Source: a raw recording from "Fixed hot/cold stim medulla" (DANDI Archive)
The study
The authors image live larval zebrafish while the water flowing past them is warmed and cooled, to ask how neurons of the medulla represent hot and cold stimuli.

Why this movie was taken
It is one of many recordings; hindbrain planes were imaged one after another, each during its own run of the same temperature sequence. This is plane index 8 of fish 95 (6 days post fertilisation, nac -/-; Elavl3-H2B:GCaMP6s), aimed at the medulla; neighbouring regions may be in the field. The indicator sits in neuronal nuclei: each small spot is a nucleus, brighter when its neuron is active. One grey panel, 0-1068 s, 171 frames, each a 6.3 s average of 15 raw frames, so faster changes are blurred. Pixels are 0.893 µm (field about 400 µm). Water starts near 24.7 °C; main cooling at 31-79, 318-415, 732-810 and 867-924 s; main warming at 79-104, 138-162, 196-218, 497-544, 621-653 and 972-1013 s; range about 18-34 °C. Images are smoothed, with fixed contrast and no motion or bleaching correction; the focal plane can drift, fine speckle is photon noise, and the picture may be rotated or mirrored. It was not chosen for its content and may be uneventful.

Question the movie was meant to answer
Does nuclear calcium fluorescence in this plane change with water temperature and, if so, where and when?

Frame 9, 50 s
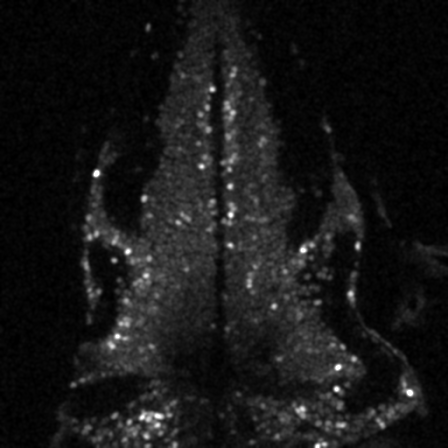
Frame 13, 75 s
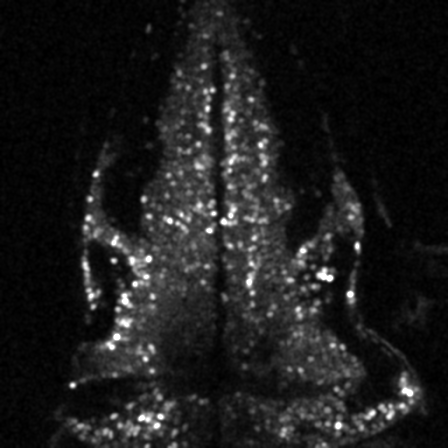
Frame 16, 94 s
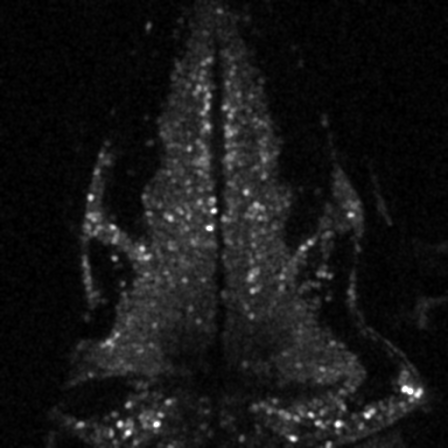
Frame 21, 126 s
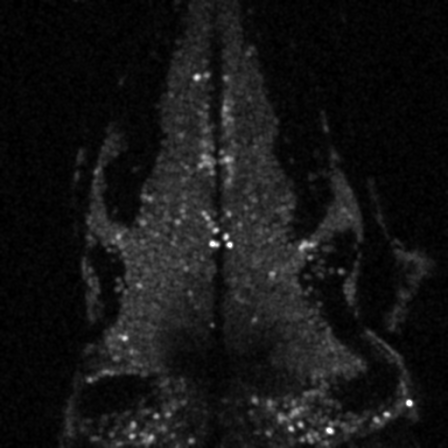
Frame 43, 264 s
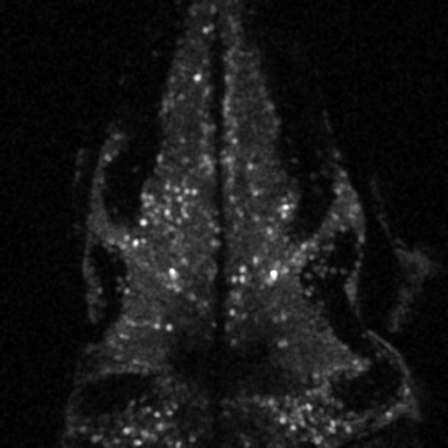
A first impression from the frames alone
Broad cold recruitment depends on cooling rate or thermal history, not on a fixed temperature. Seen: the broad response rises at 57-75 s, at 358-402 s and at 905-930 s. It is nearly absent during the slower cooling at 732-810 s. The second response is already strong at 24.7-26.6 °C, a temperature at which most of these nuclei were dim at the start, and it is the largest of the three. It follows minutes in hot water. The 732-810 s cooling also started from hot water but was slower (about 0.09 °C per second against 0.11-0.14), so prior heat alone is not sufficient. Inference: the cells weigh how fast the water cools, perhaps scaled by recent warmth. With one slow ramp and a moving focus, rate, order and depth are not separated.

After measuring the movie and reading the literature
Cold-activated hindbrain cells follow change, not fixed temperature
In five recordings from two zebrafish larvae, hindbrain cells that light up during cooling did so at warmer water temperatures when the water had started hot, and dimmed while it stayed cold; the further claim that slower cooling leaves them silent held in only one of the five.

What makes a broad set of medulla nuclei light up when water cools? The first reader saw three responses, the second beginning warmer and being largest, and near-silence during a slower cooling at 732-810 s. The inference was that cells weigh cooling rate, perhaps scaled by recent warmth.

The decisive test, fast and slow ramps in random order in one stabilised plane, does not exist here. Each movie has one slow ramp, always after the fast one, and rates differ less than twofold.

The observation is right for this movie. The second response is the largest. At 25.4-27.6 °C, cold cells chosen from other ramps reach 0.129 in the fast ramp and 0.000 in the slow one. Focus moves with temperature, but these moments are depth-matched and the same nuclei are sharp in both. Averaging into 6.3 s frames, smoothing and fixed contrast apply equally to both ramps and cannot create the contrast; they do leave few frames in the window and may hide brief motor events. The temperature summary could misplace a ramp slightly; lags of up to 12 s do not remove the effect.

The interpretation splits. No fixed temperature: supported in five of five usable movies from two fish. At 22-24 °C, cold cells are brighter when cooling began near 32 °C than near 25 °C, and they fade in the cold hold. An adapting-threshold model has the lowest mean held-out error in all five, although a static model predicts some single ramps better, including the slow ramp here. Since ramp 2 had also dropped further and lasted longer by that temperature, adaptation and accumulated cooling are not separated. The mechanism and cell identity are untested.

Slow cooling fails to recruit: one of five. In the other four, cold cells respond to the slow ramp above zero, and in two fish-95 planes at least as strongly as to the fast ramp. One ramp-2-selected analysis shows fewer cells on in the slow ramp everywhere, so a modest rate effect remains possible. Ramp 2 is the largest in three of five only. For most planes the slow ramp ended warmer than the usual onset. Why plane 8 began so early in its second ramp is unexplained; trial state is as good a guess as a special cell class.

The nearest paper opened, on mouse cold endings (PMC4591370), already describes rate dependence, adaptation and hysteresis. What is left is their appearance at population level in larval zebrafish medulla. No source paper was found, so the authors may report it.

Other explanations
1. Slow ramp stopped (25.4 °C) warmer than most cells' onset. About 0.6 as the main reason for weak slow-ramp responses generally. For: median onset 22.4-23.2 °C in ramp 2 of the other fish-95 planes; fast and slow responses similar there at matched temperature. Against: does not explain z8.
2. Trial-specific early recruitment in z8 ramp 2 (arousal, motor state). About 0.5 for the z8 anomaly. For: unique among four planes of one fish; abrupt population events exist (993 s z8, 622 s z4). Against: z8 builds over several frames. No behaviour is recorded, so untestable.
3. Depth-specific cell class in z8. About 0.2. Planes were not imaged twice.
4. Order or habituation effect on the later ramp. About 0.3 as contributor; not separable.
5. Focus drift. About 0.1 for the main contrast. It does contaminate fixed-ROI traces.
6. Static threshold plus indicator lag. About 0.1: fits with indicator lags of 3-25 s have higher mean held-out error in 5 of 5 and cannot make activity fall at constant cold.
7. Temperature dependence of GCaMP. Below 0.05: cell-specific and decays at constant temperature.

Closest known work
Nearest: PMC4591370 (opened, passages), mouse corneal cold endings and a TRPM8 model. Same: cooling response depends on change and its rate, adapts at steady temperature, shows hysteresis. Differs: peripheral endings, ramps of 0.6-1.2 °C/s. Left as new: the same kind of behaviour seen at population level in larval zebrafish medulla with ramps near 0.1 °C/s.
PMC4558426 (opened, passages): ant cold neurons, one type adapting and coding transient change, the other coding steady temperature. Same principle, different animal.
PMC12151342 (opened, passages): larval zebrafish swim initiation depends on the temperature derivative; behaviour and models, no medulla cold imaging.
From memory only, not openable: mouse spinal cool cells coding relative drops; zebrafish hindbrain heat-response types. Leads, not tests.

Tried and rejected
- Fixed-location ROI traces as main evidence: focus drift gives a false slow rise.
- Whole-field bright count alone: includes heat-active nuclei (hot-period excess up to 0.0185 in z4), so the slow-ramp ratios 0.52, 1.09, 0.75, 0.67 were rechecked in cold-cell masks with heat-bright nuclei removed; the result stood, with slow slightly above fast in z11.
- Static and pure-rate models: higher mean held-out error in five of five, though not on every ramp.
- Per-nucleus Z scores: agree in z8 (on at 25.4-27.6 °C: 28% fast, 4% slow), but in the other planes too show fewer cells on in the slow ramp (11 v 5%, 6 v 3%, 15 v 7%, 67 v 25%). This runs against the count result; ROIs were chosen on ramp 2 and number only 12-94, so it is biased towards ramp 2.
- Fish 90: unusable.

